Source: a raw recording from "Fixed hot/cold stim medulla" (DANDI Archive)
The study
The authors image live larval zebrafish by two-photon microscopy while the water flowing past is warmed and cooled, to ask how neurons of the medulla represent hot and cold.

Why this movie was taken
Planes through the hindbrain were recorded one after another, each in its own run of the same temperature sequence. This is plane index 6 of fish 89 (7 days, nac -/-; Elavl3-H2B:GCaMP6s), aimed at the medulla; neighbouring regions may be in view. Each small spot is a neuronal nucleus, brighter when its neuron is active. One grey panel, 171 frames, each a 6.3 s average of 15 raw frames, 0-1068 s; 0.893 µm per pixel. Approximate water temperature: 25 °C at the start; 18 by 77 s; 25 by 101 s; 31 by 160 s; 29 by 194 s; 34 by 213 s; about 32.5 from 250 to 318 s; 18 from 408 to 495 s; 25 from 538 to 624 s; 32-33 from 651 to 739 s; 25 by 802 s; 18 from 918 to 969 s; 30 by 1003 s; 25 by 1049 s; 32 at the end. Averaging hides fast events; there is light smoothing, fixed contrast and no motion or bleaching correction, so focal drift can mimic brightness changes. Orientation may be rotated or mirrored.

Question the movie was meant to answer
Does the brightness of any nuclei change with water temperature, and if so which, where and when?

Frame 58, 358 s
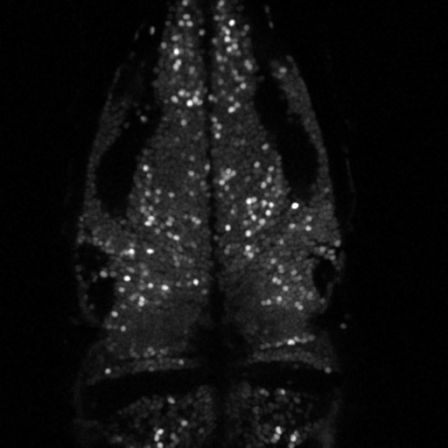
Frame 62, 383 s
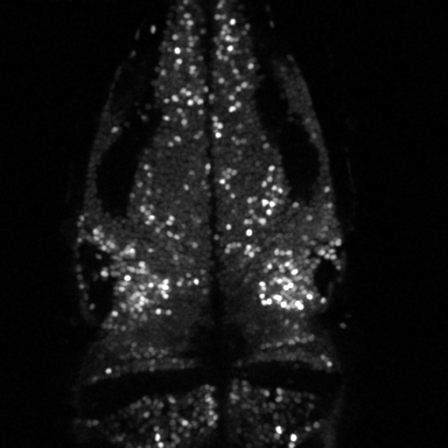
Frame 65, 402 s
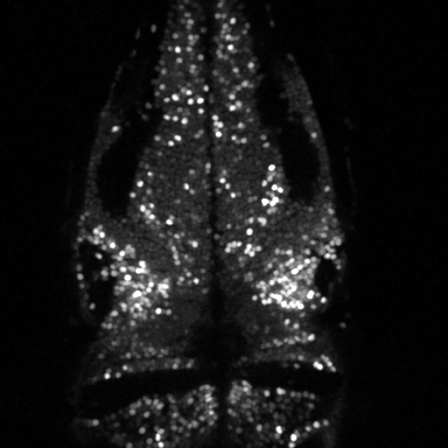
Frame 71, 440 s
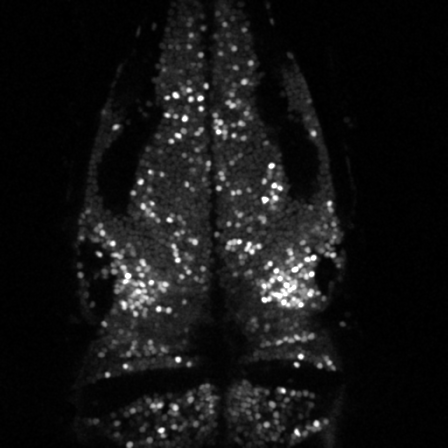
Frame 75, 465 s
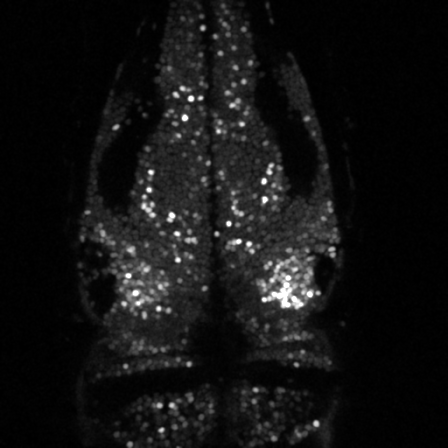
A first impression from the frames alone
Cold-linked neurons may compare present water with a running memory of recent temperature. Seen: at about 25 °C the population is dense at 810 s, after a long warm hold and steady cooling. It is sparse by 854 s after about 50 s near 25 °C, and almost silent at 1043-1049 s, after cooling at a similar rate (about 0.11-0.12 °C/s) from a peak of 30 °C that lasted only seconds. It surges at 880-892 s when cooling resumes, and releases near 20 °C each time warming starts after a cold hold. Neither temperature nor instantaneous rate alone explains all of this. Inference: the drive may follow (recent average minus current temperature), with a memory of tens of seconds, plus a smaller absolute-cold term. One adaptive reference would account for the hysteresis, the pause at 854 s and the weak final response. A small focal shift at 1043 s and slow nuclear calcium limit the claim.

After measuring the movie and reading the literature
Fish cold-linked neurons depend on recent temperature
In a young zebrafish, a dense patch of brainstem nerve cells responded very differently to nearly the same water temperature depending on what the temperature had been over roughly the previous half-minute or longer.

A dense patch of nuclei on each side of the rostral hindbrain lights up when water cools. The first reader noticed that its brightness near 25 °C depends on what came before. Nucleus by nucleus, this holds. Of 56 nuclei selected only for activity in the cold hold, 55 were brighter at 804-823 s, after a long warm hold and steady cooling, than around the last cooling to 25 °C (medians 1.63 and 0.20). In a closer temperature match, 24.6 against 24.2 °C, 45 of 56 differed. Other nuclei in the plane showed no such pattern (299 of 552). The last ramp was faster than the earlier one, so its weaker response is not due to slower cooling. One detail failed: release is near 20 °C only on slow warming.

Focus moved during the recording, but moments with well-matched planes fall in windows that still differ, and the brightest pixels anywhere in the box rank the same way. Averaging over 6.3 s is too short to create it.

The missing test comes first: no run changed warm-hold length alone. What could be run was prediction of held-out stretches. In the main cluster, level plus instantaneous rate plus calcium decay reached 0.860, level plus fatigue 0.913, and level plus a leaky reference 0.968, with a memory near 31 s. The reference beat rate in seven of seven blocks and fatigue in six. Among single nuclei it was best in 38 of 56, fatigue in 15, rate in 3, but only 24 preferred it clearly.

Several results narrow the claim. A running average minus present temperature is algebraically a slowly smoothed cooling rate, and a lagged level-plus-rate model fits equally well. Fatigue did better in the last block and in a quarter of nuclei. A 20 s error in stimulus timing would erase the advantage, although all fits then worsen. The strict same-temperature contrast repeats in fish 71 (29 of 33 cluster nuclei) and in the dorsal plane of the same fish, though there without specificity; it is absent or marginal in two ventral planes and in fish 94. The effect therefore belongs to this cluster, not to cold cells in general.

Seen: history dependence, and slow filtering that predicts it. Untested: its cause, and whether skin receptors or the brain supply it. TRPM8 adaptation, and mouse withdrawal set by temperature difference, are established, so adapting receptors could suffice (inference). The record reports no result and its paper was not found. I read this as a new case of a known principle. The deciding experiment is identical cooling ramps after warm holds of different length, with no preceding cold.

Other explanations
1. Level + instantaneous rate + calcium decay (the named refuter): about 5% for the main cluster. Loses in 7/7 blocks, worst at 739-863 s (3.44 vs 0.42). Calcium decay cannot hold the 802-823 s activity, since the cluster falls from 2.5-2.8 at 986 s to 0.2-0.6 at 999 s.

2. Activity-dependent fatigue or inhibition after cold: about 25%, alone or as a partner. Most quiet ~25 °C moments follow strong cold activity; it is best in 15/56 nuclei and beats the reference in the last block (0.30 vs 0.44). Against: lower overall (0.913 vs 0.968), and it predicted a rise over 810-854 s (1.50 to 1.77) where data fell from 1.96 to 0.81 (that fit had fixed initial fatigue).

3. Separate cooling and cold inputs without slow memory ('mix'): 0.820, unlikely.

4. Focal drift: real, under 5% as the cause in the main movie. In plane 1 it does compromise the last-ramp contrast.

5. Sensor-to-fish delay: a pure delay cannot silence cells after cold, and fits worsen with it, but it could bias tau.

6. Behaviour or arousal: no tail data; not excluded as a modulator.

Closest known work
- Nearest opened: PMC7153793 (passages). TRPM8 adapts via PLC and PI(4,5)P2; it cites that mouse cold withdrawal follows the difference from the standing surface, not absolute temperature. Same: cold response relative to recent background. Differs: mammalian channel and behaviour. Left as new: a located fish hindbrain population with a filter time fitted near 30 s.
- PMC13171105 (opened passages): mouse cold-selective lamina I projection neurons; notes Trpm8 afferents likely adapted at 25 °C. Differs: mouse; no history model in the passages read.
- PMC10624821 (opened passages): fly second-order neurons responding to temperature change largely independent of baseline. Differs: fly, fast ON responses to heating or cooling.
- PMC4197096 (dynamic set point for thermal adaptation, cited): could not be opened.
- PMC6078807, tried from memory: could not be opened.
- PMC12963418 (abstract only): luminance level and change in zebrafish anterior hindbrain; loose analogue.

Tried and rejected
- A general claim for all cold cells: rejected. The strict contrast fails in planes 13 and 15 and fish 94, and is not specific in plane 1. My earlier reading of '5 of 5' was too generous.
- Silence at 547-590 s as evidence: the plane moved then, so I relied on plane-matched times.
- First fatigue model started from zero adaptation (0.851); with free start and first block dropped, 0.913.
- Reference without absolute cold: 0.927 vs 0.955, supporting a level term.
- Lagged level+rate vs reference: not separable (4 of 7 blocks).
- Per-nucleus fits first stopped at 49; completed for 56.
- PMC5011476, opened from memory, was unrelated.

